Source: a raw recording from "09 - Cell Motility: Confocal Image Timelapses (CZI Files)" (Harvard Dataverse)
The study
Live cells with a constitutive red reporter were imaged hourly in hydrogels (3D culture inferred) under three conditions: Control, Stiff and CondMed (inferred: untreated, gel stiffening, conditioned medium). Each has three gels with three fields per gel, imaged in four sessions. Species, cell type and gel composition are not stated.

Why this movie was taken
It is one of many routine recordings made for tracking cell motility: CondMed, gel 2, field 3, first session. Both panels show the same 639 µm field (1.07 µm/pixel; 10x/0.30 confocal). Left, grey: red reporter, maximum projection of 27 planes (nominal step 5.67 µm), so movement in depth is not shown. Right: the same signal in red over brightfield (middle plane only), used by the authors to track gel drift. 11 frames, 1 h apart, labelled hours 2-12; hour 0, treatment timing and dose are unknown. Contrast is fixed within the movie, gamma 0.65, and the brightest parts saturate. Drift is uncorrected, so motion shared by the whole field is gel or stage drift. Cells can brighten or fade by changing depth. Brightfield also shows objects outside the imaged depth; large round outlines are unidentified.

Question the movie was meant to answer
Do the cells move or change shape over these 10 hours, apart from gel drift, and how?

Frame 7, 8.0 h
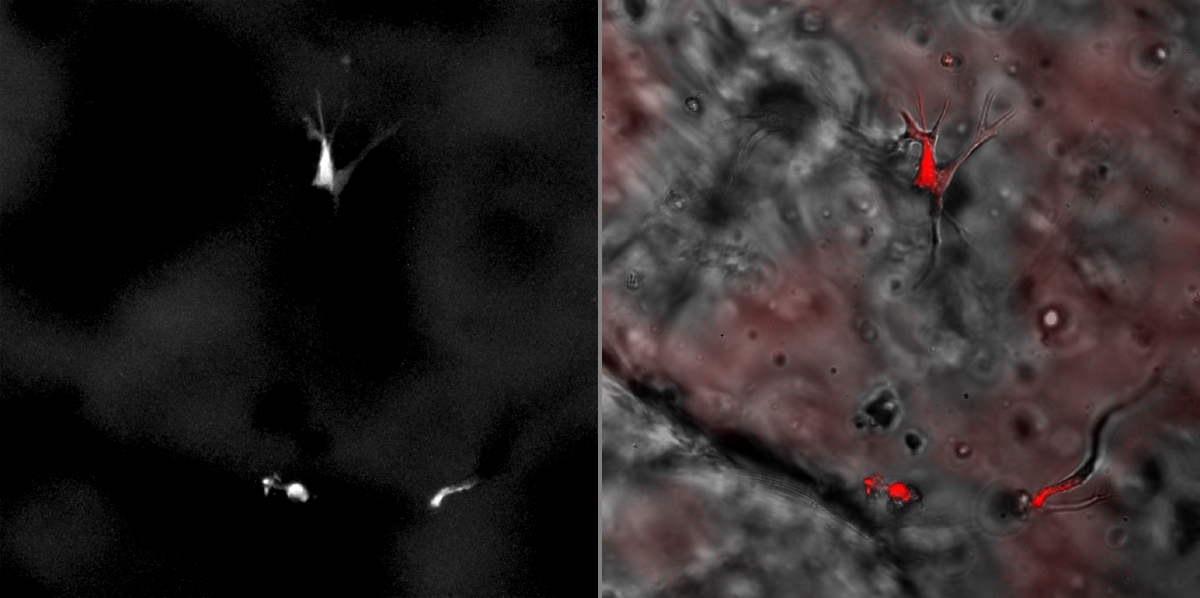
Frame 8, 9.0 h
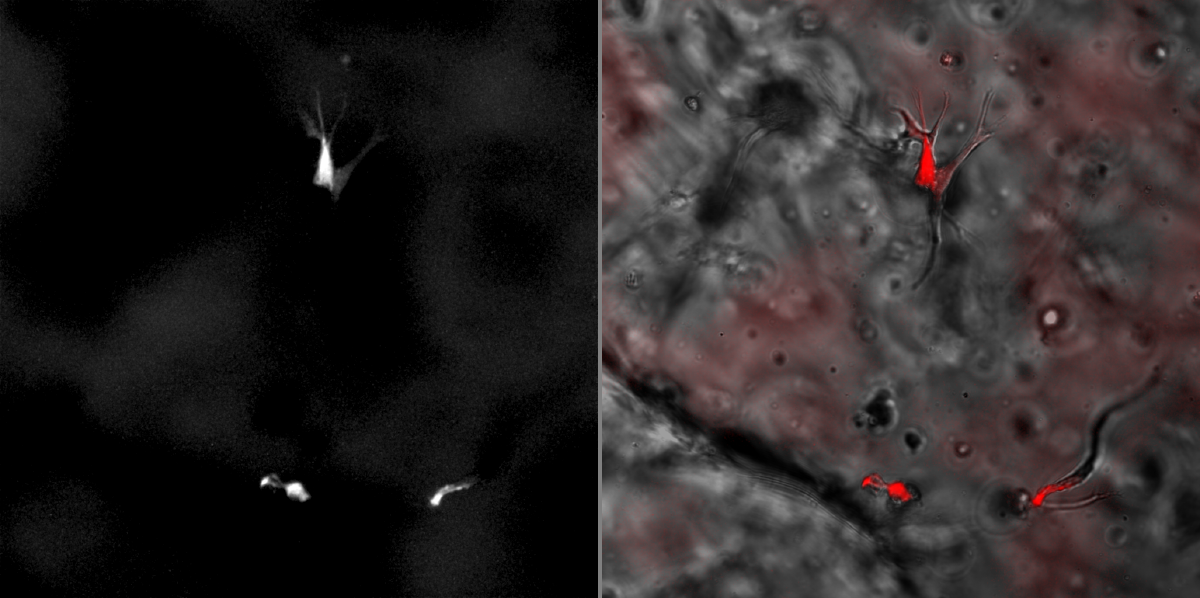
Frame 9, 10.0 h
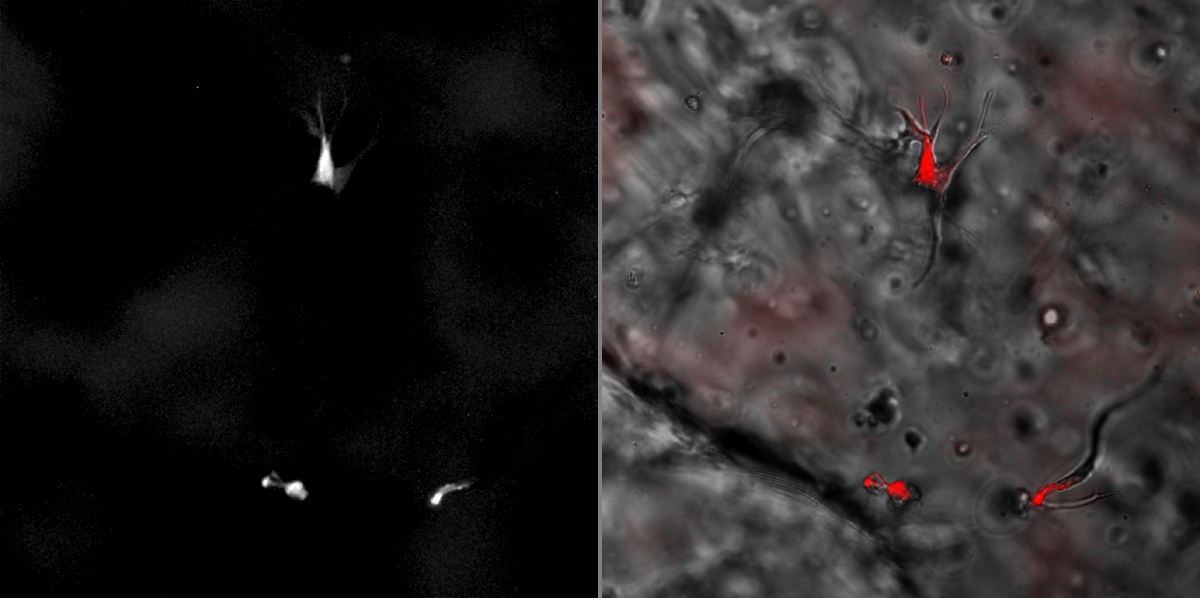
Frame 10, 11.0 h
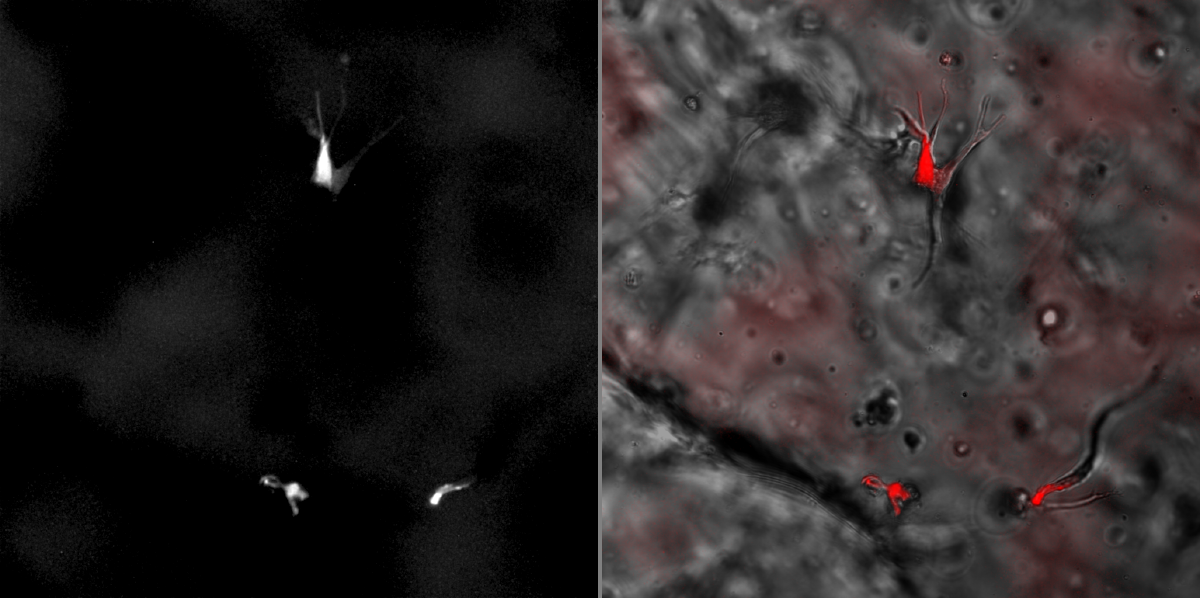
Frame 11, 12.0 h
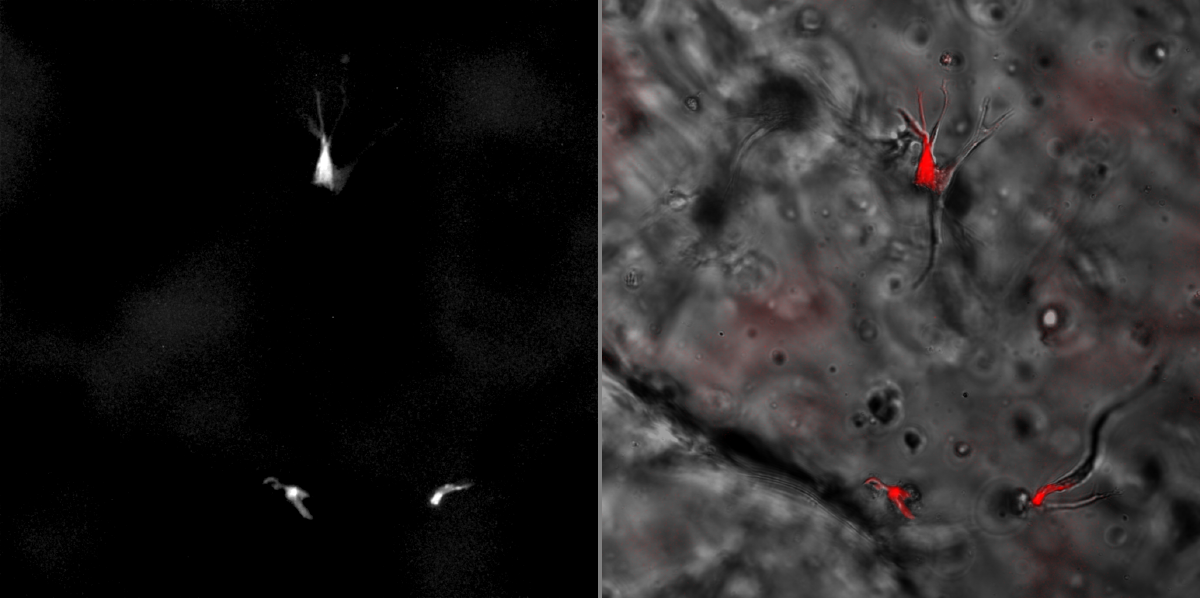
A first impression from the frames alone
A prong is lost and then regrows along its own former path. Seen: the outer prong retracts by about 30 µm between 8 and 9 h, stays short at 10 h with a faint thread ahead of it, and returns along that line at 11 h, persisting at 12 h. The adjacent prong stays sharp throughout, which argues against a focus change. Established: retracting cells can leave retraction fibres, and cells in degradable matrices can leave channels; either can guide regrowth. Inference: the gel or a membrane thread here keeps a spatial memory of the arm. Only one cycle is seen.

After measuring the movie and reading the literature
Cell arm regrows along its own old path
Once, in one cell, a roughly 30-micrometre branch of an arm disappeared for about two hours and then grew back along nearly the same line, where a faint trace had remained; what the trace is, and whether it guided the regrowth, was not tested.

What cannot be decided comes first. This is one prong in one cell, with 0 of 5 other movies showing a clear equivalent. Whether the gel guided the regrowth needs labelled gel and membrane, raw stacks and many events; none is available. The one test of trace width that could be run came out uninformative, as described below.

The branched cell holds a forked arm at its upper right. With gel drift removed, the outer prong is sharp from 2 to 8 h, reduced to a faint trace at 9 and 10 h, about two-thirds back at 11 h and near full length at 12 h. About 30 pixels (32 µm) are lost.

The loss is a real shape change. Fluorescence in the prong falls from 11.4 at 8 h to -0.2 and -0.7, then returns to 7.4, while the shaft of the same arm stays lit. The fluorescence is projected through depth, so movement between imaged planes would not remove it. The neighbouring prong stays sharp. The projection does hide depth, so the old and new paths are compared only in the plane of the image.

In that plane they agree: 0 to 1 degree in angle and at most 0.5 pixel (about 0.5 µm) sideways.

Between loss and return a faint trace lies on the path. Overall it matches the 8 h profile at r = 0.87 and 0.91, against a null 99th percentile of 0.68-0.69, although one of 1,688 null strips at 9 h did better. The match comes mainly from the middle third; the inner and outer thirds give 0.23-0.69 and 0.37-0.43, and the contrast is little above background. Averaging along the strip therefore makes it look more continuous than it is.

The trace looks two-edged, which suggested an empty channel. But other thin processes in this movie show similar fringe spacing, so the optics could produce that look from a thread. I put an emptied channel at 0.45 and a residual sheath, thread or thinned prong at 0.42.

The record does not mention this behaviour. The nearest paper opened, PMC6175826, already shows protrusion cycles, persisting traces and lasting channels later used by cells in plastic gels. PMC8257581 shows whole cells retracing footprints on surfaces. What remains is a cleanly measured single-branch return: a new example of a known kind of behaviour, not evidence of a new mechanism.

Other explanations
1. Residual membrane sheath, retraction thread, or a prong thinned below detection and refilled: about 0.42. For: exact retracing, weak trace, beaded look. Against: no reporter detected at 9-10 h, but a thin thread could be too dim. Not excluded by any measurement.
2. Regrowth set by the cell's own arm geometry or by fixed gel structure, without memory: about 0.08. One event cannot test it.
3. Focus or tilt change: about 0.04. Against: the depth-projected reporter also vanishes and the neighbouring prong stays sharp.
4. Artefact of drift, repeated frames or scaling: about 0.01. Drift was corrected; the shaft is a same-frame control.

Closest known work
Nearest: PMC6175826 (opened at passages). MDA-MB-231 cells in plastic alginate-based gels show hour-scale oscillating protrusions; labelled gel stays densified where protrusions formerly extended; lasting channels persist 3 h after lysis; cells migrate through channels opened by protrusions. Same: cycles, a persisting trace, reuse of an opened path. Different: gel labelled, many cells, protrusions 10-20 µm or more. Left as new: only a measured co-axial return of one individual side-prong, 1 event, not found in the passages read.
PMC8257581 (opened at passages): MDCK cells retrace footprints on 1D/2D patterns; whole cells, on surfaces.
PMC3857815 (opened at passages): HT-1080 and fibroblasts in degradable PEG gels; split protrusions retract; no path reuse in the passages read.

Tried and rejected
- Focus change: rejected by depth-projected fluorescence and the neighbouring prong.
- Residue as pure noise: unlikely, from null strips and sideways-shifted strips, though it is weak and uneven along its length.
- Residue as full-width hollow outline (my own earlier reading): withdrawn, because similar fringe spacing appears on other processes.
- Sub-0.3 µm retracing: withdrawn; segments differ by up to 0.5 px.
- Automatic search for a rate: too many false hits.
- Stiff gel2 im3 branch: late dimming only, no regrowth.
- Lower-right process of the same cell: fades after 5 h, ambiguous with focus, no clear return.

